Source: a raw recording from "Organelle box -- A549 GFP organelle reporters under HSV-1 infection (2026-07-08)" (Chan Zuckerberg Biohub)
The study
Live A549 human lung adenocarcinoma cells, each well carrying one GFP-tagged organelle marker, were left uninfected or given mCherry-tagged herpes simplex virus 1 (HSV-1) at MOI 3 and imaged on a spinning-disk confocal. The collection lets organelles be compared with and without infection.

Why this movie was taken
It is one of 32 infected fields (wells B4, C4) with the peroxisome marker PEX3; 18 uninfected fields (A4, D4) are controls. It was not chosen for what it shows and may be uneventful. Four panels of one field: top left, GFP-PEX3 (maximum projection, which may not span the cells' whole depth); top right, label-free phase; bottom left, viral mCherry, which fills infected cells; bottom right, Hoechst (DNA). The last three are single planes. Seven frames, at 0, 3, 6, 9, 12, 15 and 18 h after virus was added; 0.351 µm per pixel. Fluorescence is shown at gamma 0.7 with fixed contrast; the brightest parts can saturate. Bleaching, drift and focus are uncorrected, and cells can move, divide or detach unseen between frames.

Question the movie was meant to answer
Do the peroxisome signal, cell shape, viral mCherry and nuclei change over 18 h after virus is added, and if so when, in which cells, and differently from uninfected controls?

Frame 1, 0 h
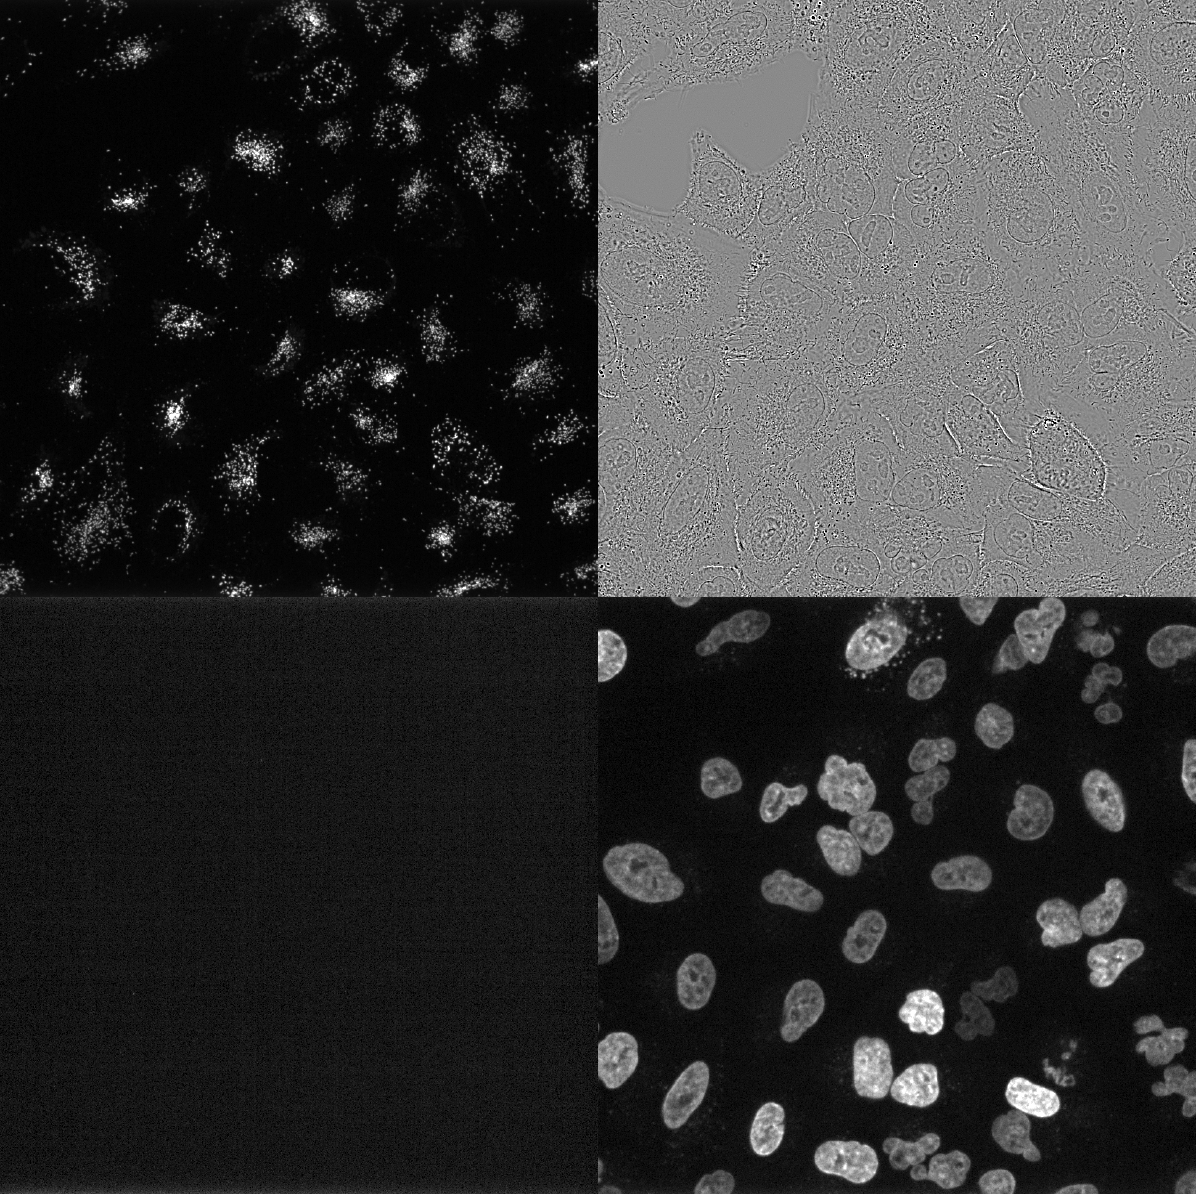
These A549 cells form a nearly confluent epithelial sheet, and GFP-PEX3 marks their peroxisomes. PEX3 sits in the peroxisomal membrane, where it docks PEX19 to insert other membrane proteins. Peroxisomes break down very-long-chain fatty acids, handle hydrogen peroxide, help make plasmalogens, and carry some of the antiviral adaptor MAVS. In other work, HSV-1 blunted peroxisomal MAVS signalling and herpesviruses expanded peroxisomes, possibly to supply envelope lipids, so number and position are both worth following here.

At 0 h the cells look as they would before viral gene expression. No cell shows mCherry above background, as expected, since the virus must enter, deliver its genome to the nucleus and express the reporter first. Peroxisomes are discrete puncta, packed beside the nucleus in many cells, probably around the microtubule-organising centre, but scattered or ringing the nucleus in others. Their brightness also varies from cell to cell before infection shows. The cells are flat and spread, with one open gap in the sheet.

Most nuclei are smooth ovals with textured chromatin, but several are already lobed or fragmented-looking, and one cell has Hoechst-positive specks around its nucleus. Odd nuclear shape alone therefore cannot later be credited to the virus.

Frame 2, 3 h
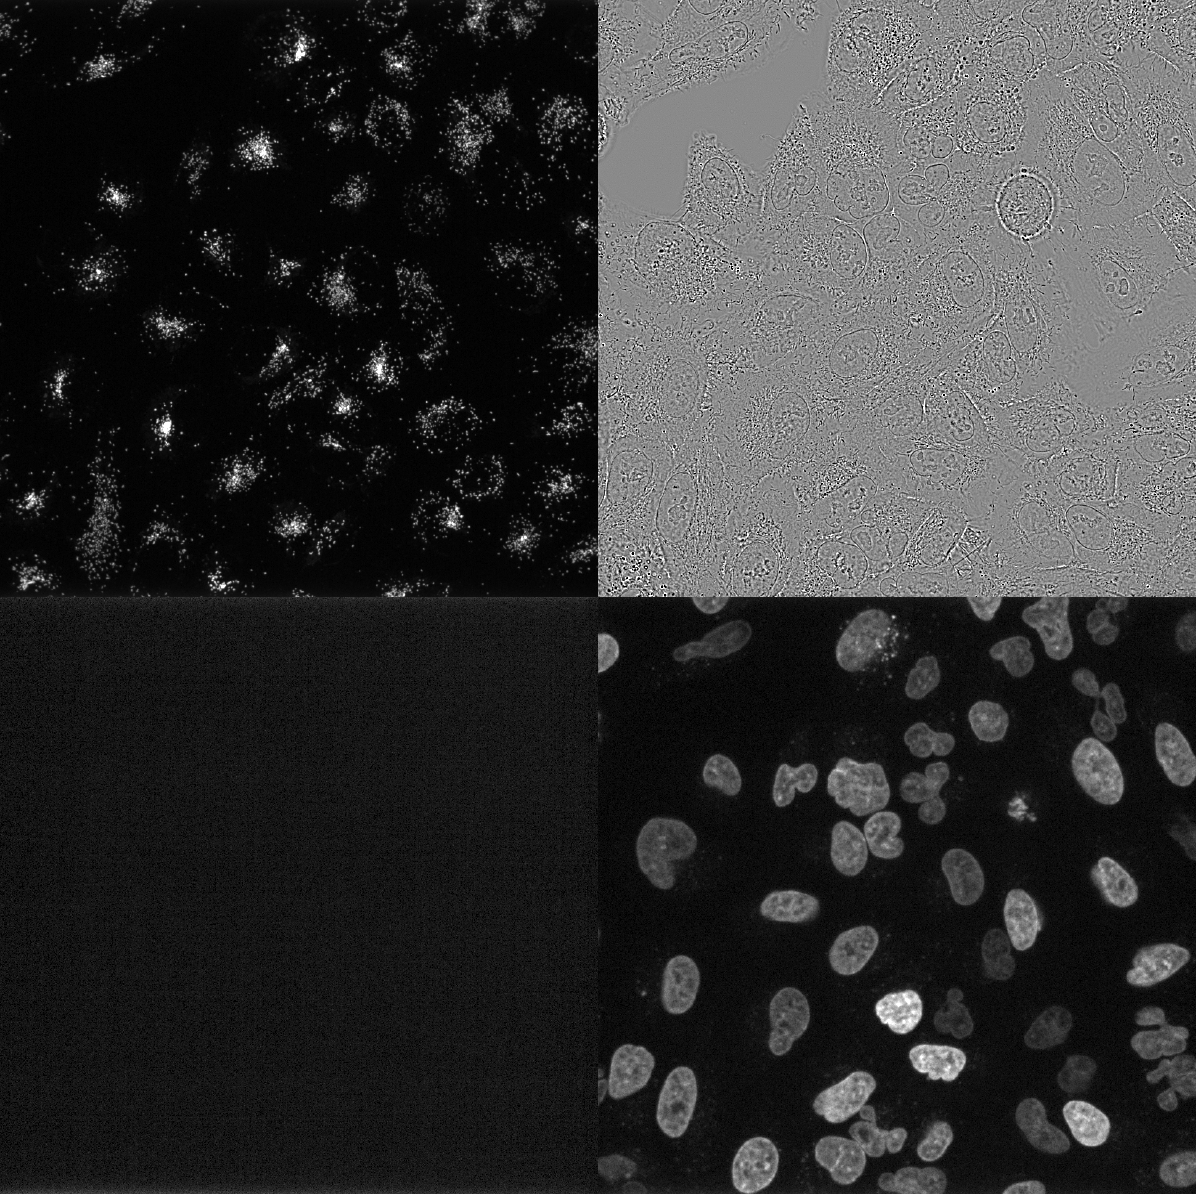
At 3 h the cells are still moving and dividing, and no mCherry rises above background. Virus may already have entered and begun immediate-early expression, but the reporter cannot show this yet.

One cell has rounded up for mitosis, with condensed chromosomes inside a smooth, round outline. Its peroxisomes are dim and dispersed through the cytoplasm, not packed beside a nucleus, as expected when the interphase microtubule array gives way to a spindle; scattering helps share them between daughters. The thread-like Hoechst cluster present at 0 h was probably another mitotic cell, not a fragmented nucleus: two small, dim nuclei now lie there, each with its own peroxisomes, fitting a division completed between frames.

Elsewhere most peroxisomes remain juxtanuclear, and lobed nuclei persist without obvious collapse. Neighbouring cells have shifted, opening a second gap in the sheet, probably through ordinary migration. So peroxisome dispersal can reflect the cell cycle, and nothing here is attributable to HSV-1.

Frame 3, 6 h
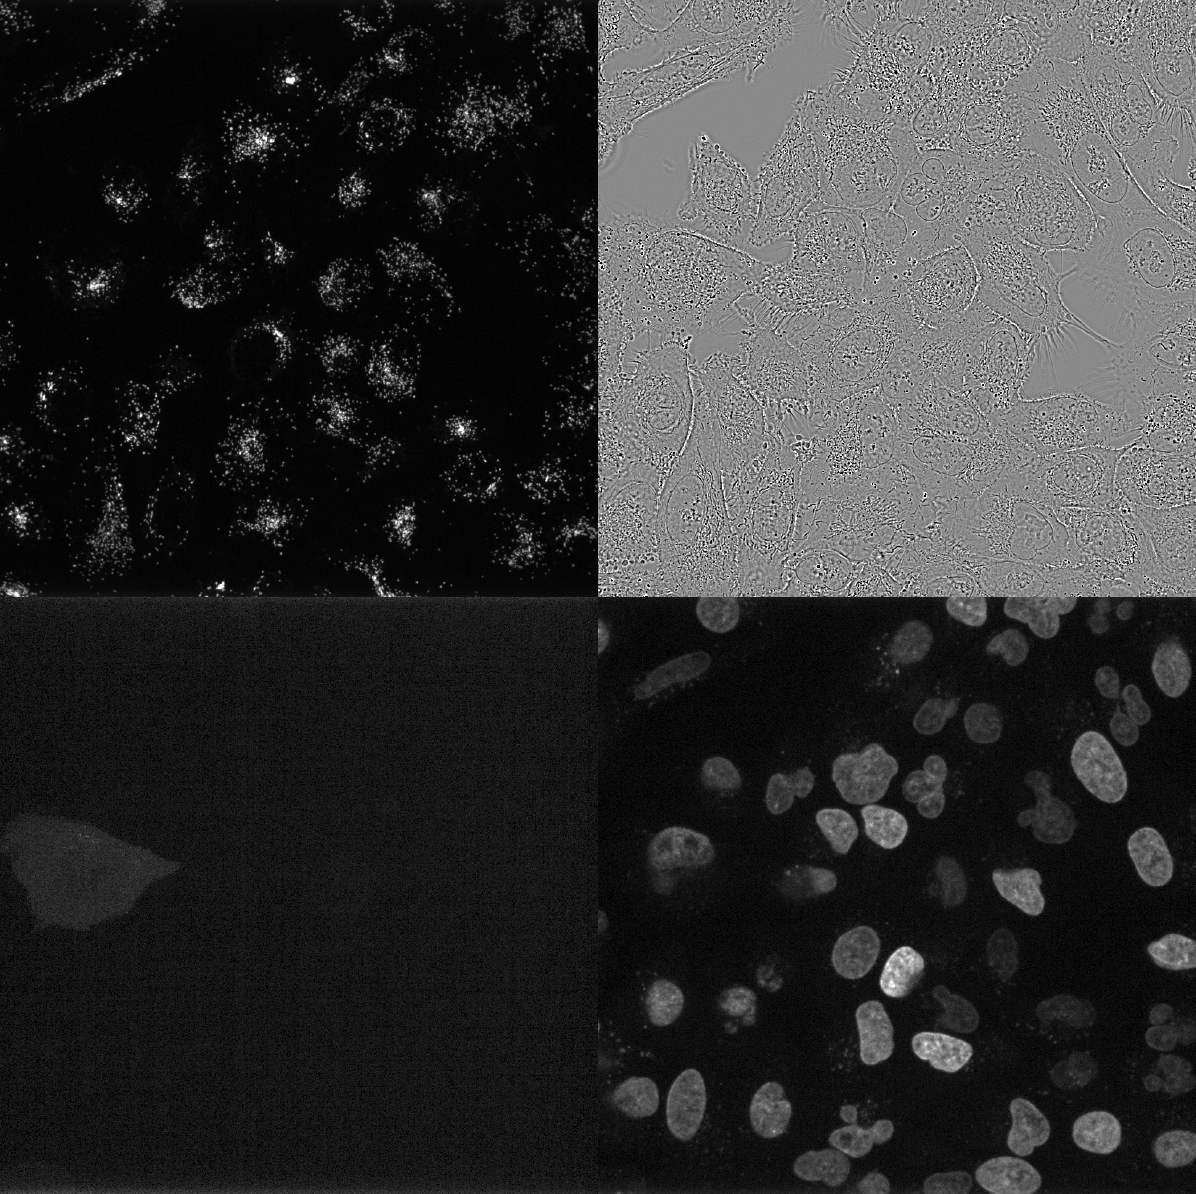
By 6 h a few cells have begun expressing the viral reporter. In the clearest, called the first cell below, mCherry weakly fills a broad, spread cell throughout, as expected for diffusible protein; two cells cut by the field edge are fainter still. Their viral genomes have therefore reached the nucleus and are being transcribed. Other cells remain at background; at MOI 3 many probably carry virus but lag in expression, or effective infection was lower than intended.

The first cell's peroxisomes are still clustered beside its nucleus, much as at 3 h, so early expression has not visibly dispersed them. Its nucleus has become more dome-shaped with dark patches, but it was already indented and textured, so replication compartments would be a guess.

The mitotic cell has apparently flattened, with peroxisomes regathered into a cluster. A dim, lobed nucleus now lies there, suggesting mitotic exit, perhaps abnormal, since two clear daughters are not evident. Elsewhere, reporter-negative cells migrate and trail retraction fibres at gap edges, and peroxisome patterns vary without mCherry.

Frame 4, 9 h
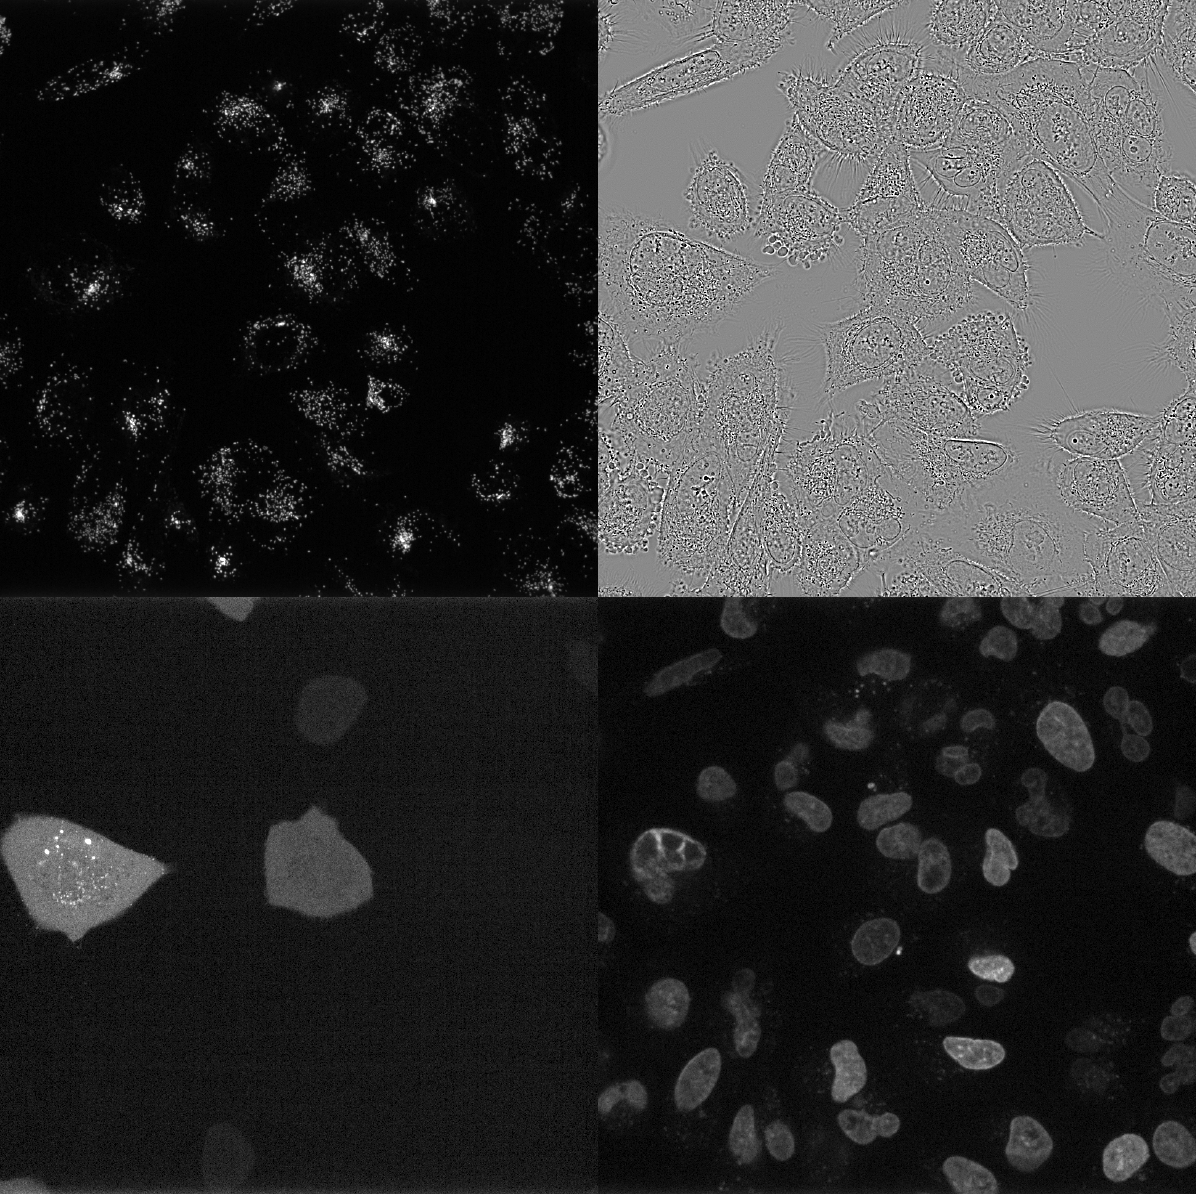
By 9 h the first mCherry-positive cell has probably moved into viral DNA replication. Its reporter is much brighter, and its nucleus now holds large Hoechst-poor spaces divided by strands of compacted chromatin, as expected when HSV-1 replication compartments grow and push host chromatin aside. This makes the dark patches at 6 h plausible early compartments. Bright mCherry puncta, almost absent at 6 h, have also gathered around that nucleus; they may be reporter in vesicles or aggregates, and cannot be called virions.

Expression now varies among cells: a second spread cell is moderately positive, and a few others, some at the field edge, are fainter or only partly in view, so cells enter expression hours apart. The second cell's area includes a nucleus with a dark centre, perhaps an early compartment. Peroxisomes stay clustered beside the nucleus in the first cell, so this nuclear remodelling has not visibly dispersed them.

The sheet is now coming apart: cell-free area has risen from about 7% to 16% of the field as cells contract, and several mCherry-negative cells bleb. Uninfected fields stay closed or keep closing their gaps over the same hours, so routine imaging stress alone is an unlikely cause. Infection not yet reported by mCherry, or signals from infected neighbours, could explain it.

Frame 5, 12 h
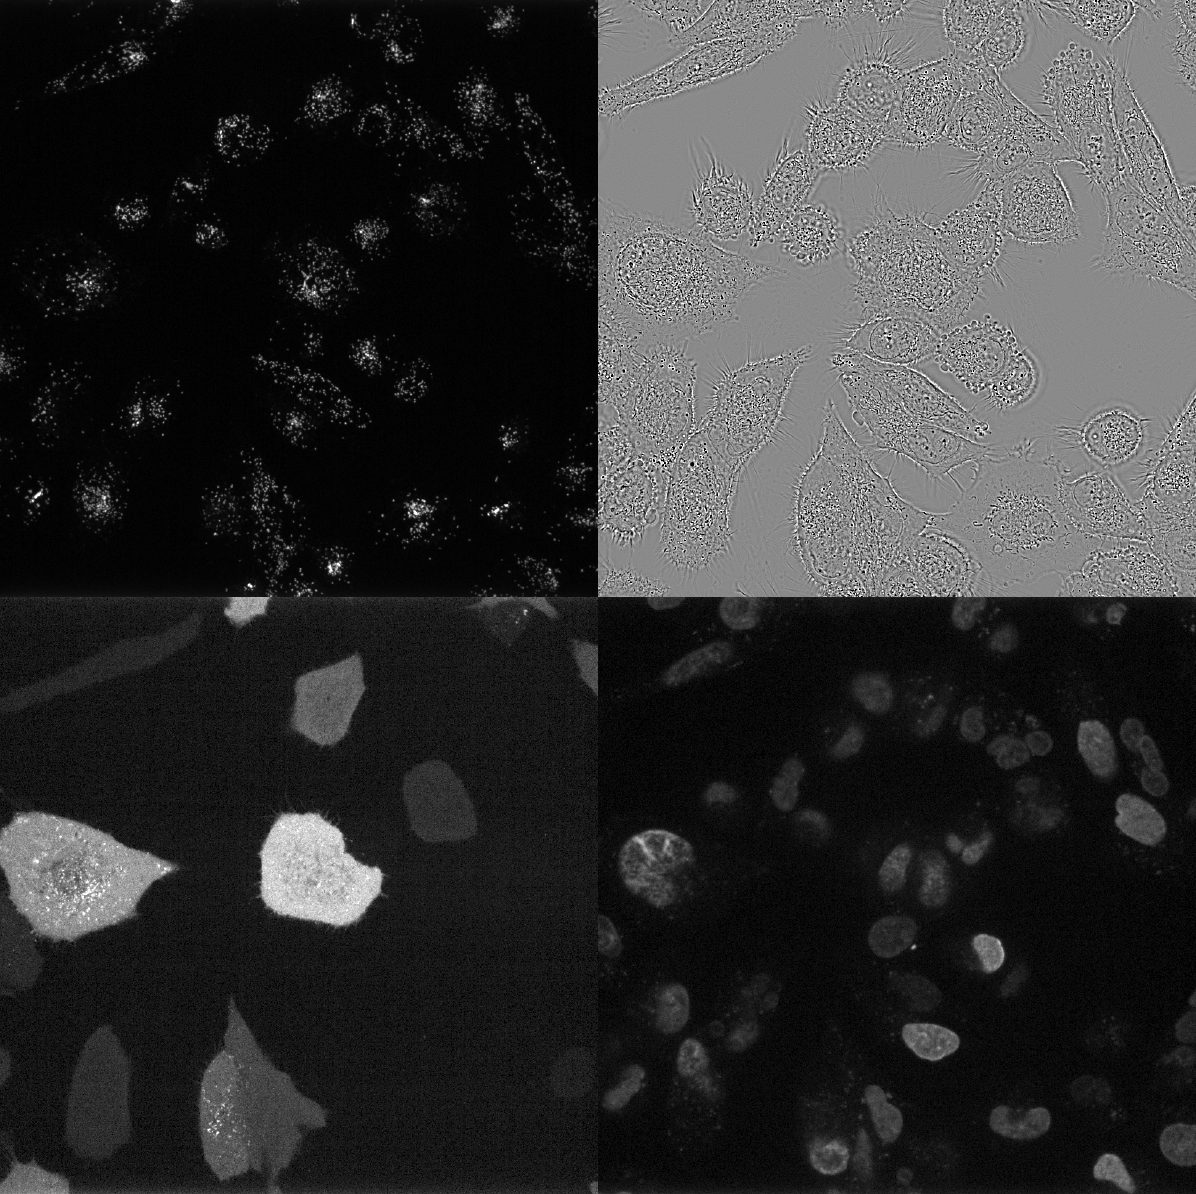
By 12 h, infection is advancing asynchronously across the sheet. The second mCherry-positive cell now outshines the first, while the long cell and several others have newly risen above background. These latecomers could be slow primary infections or spread from neighbours; timing alone cannot separate them.

In the first cell, the nucleus has become rounder. Thick chromatin strands still divide the Hoechst-poor spaces on one side, while the rest has turned into a finer mesh, consistent with growing replication compartments. Its small mCherry puncta have multiplied around the nucleus and reached the cell tip. Similar puncta fill a brightening cell whose nucleus is ring-like with a darker interior, so they recur during infection, though their identity remains unknown.

The second cell appears to contain two nuclei, both mottled. Its peroxisomes now form a broader cloud around a persistent central cluster, perhaps early redistribution. The first cell's remain juxtanuclear, so dispersal is not consistent. Across the field, PEX3 signal falls by about 30% in these three hours, a drop not seen in uninfected fields; contraction and thicker cells may contribute, so lost peroxisomes are not proven.

Cell-free area reaches about a quarter of the field; one mCherry-negative cell has rounded without visible mitotic chromosomes, so contraction is not confined to reporter-positive cells.

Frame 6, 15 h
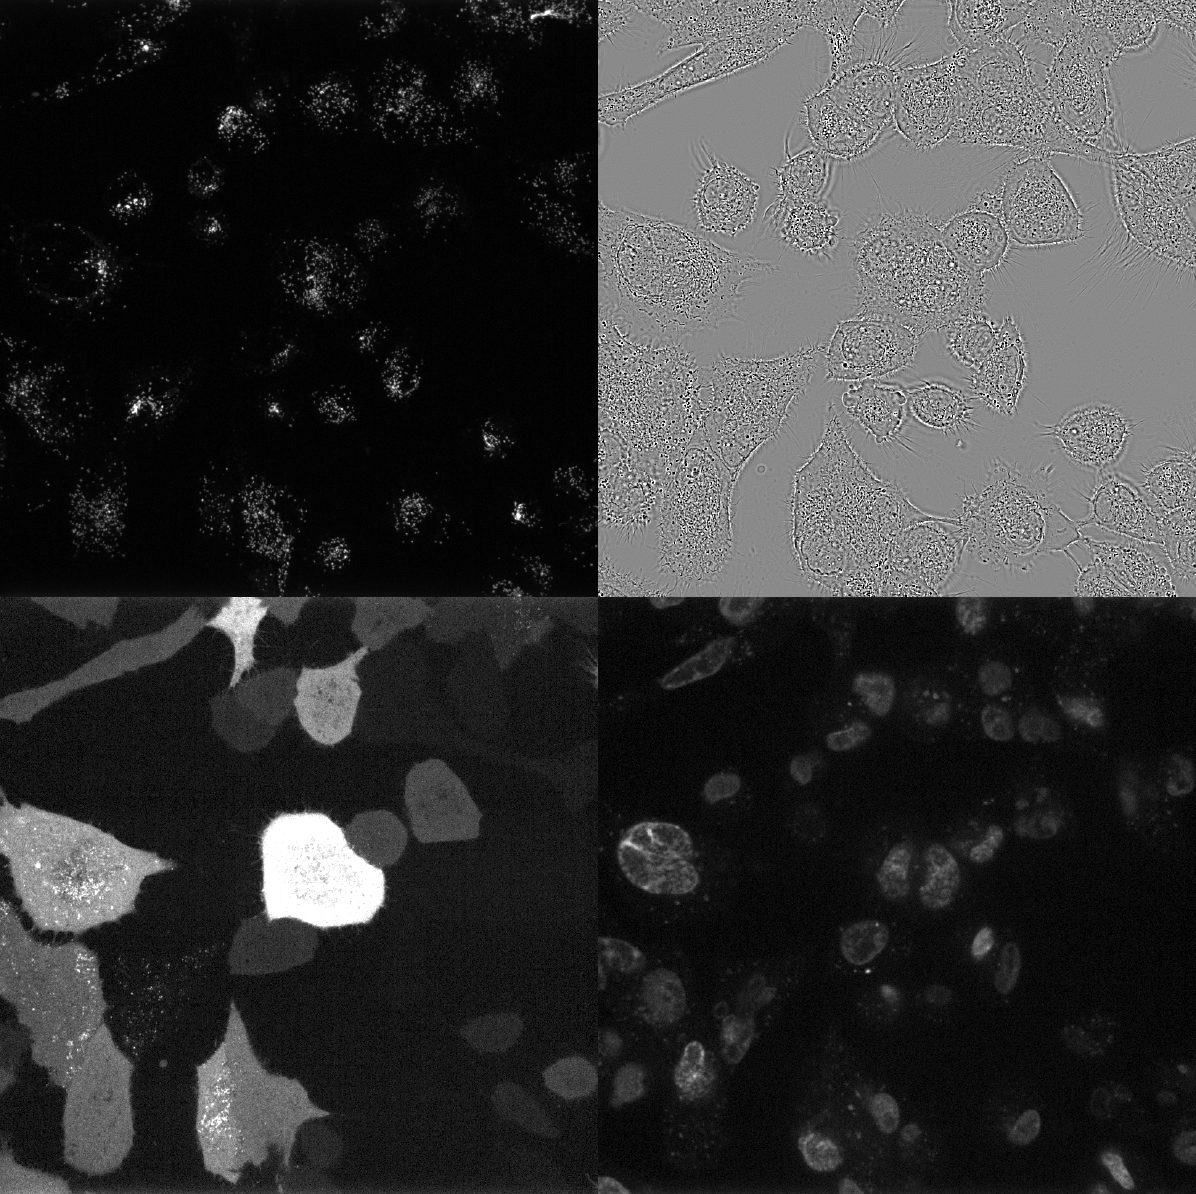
By 15 h viral expression has spread to cells covering over a third of the field. The second mCherry-positive cell is now largely saturated, while the first has roughly plateaued, and many cells have newly crossed background. Two touch the brightest cell, consistent with contact spread, but other latecomers are remote, so slow primary infection remains possible. The cell that was rounded and reporter-negative at 12 h is now faintly positive and partly respread, so its rounding was reversible rather than death.

In the first cell, the nucleus is large and oval, about 1.5 times its 3 h area, with chromatin pressed into a rim and strands around Hoechst-poor spaces, fitting mature replication compartments. Another positive cell's nucleus now shows a Hoechst-poor pocket and coarse mesh, so the change is spreading between cells. The first cell's PEX3 signal forms a lateral cluster plus a faint ring around the nucleus. Puncta in the ring may be peroxisomes displaced by nuclear swelling, but part of it is continuous, perhaps PEX3 in the ER or nuclear envelope. The second cell keeps a broad peroxisome cloud, densest between its two nuclei.

mCherry puncta also gather in a spread cell with almost no diffuse reporter, beside a positive group. Uninfected cells show virtually no such puncta, so autofluorescence is unlikely; uptake from neighbours or very early expression are both possible.

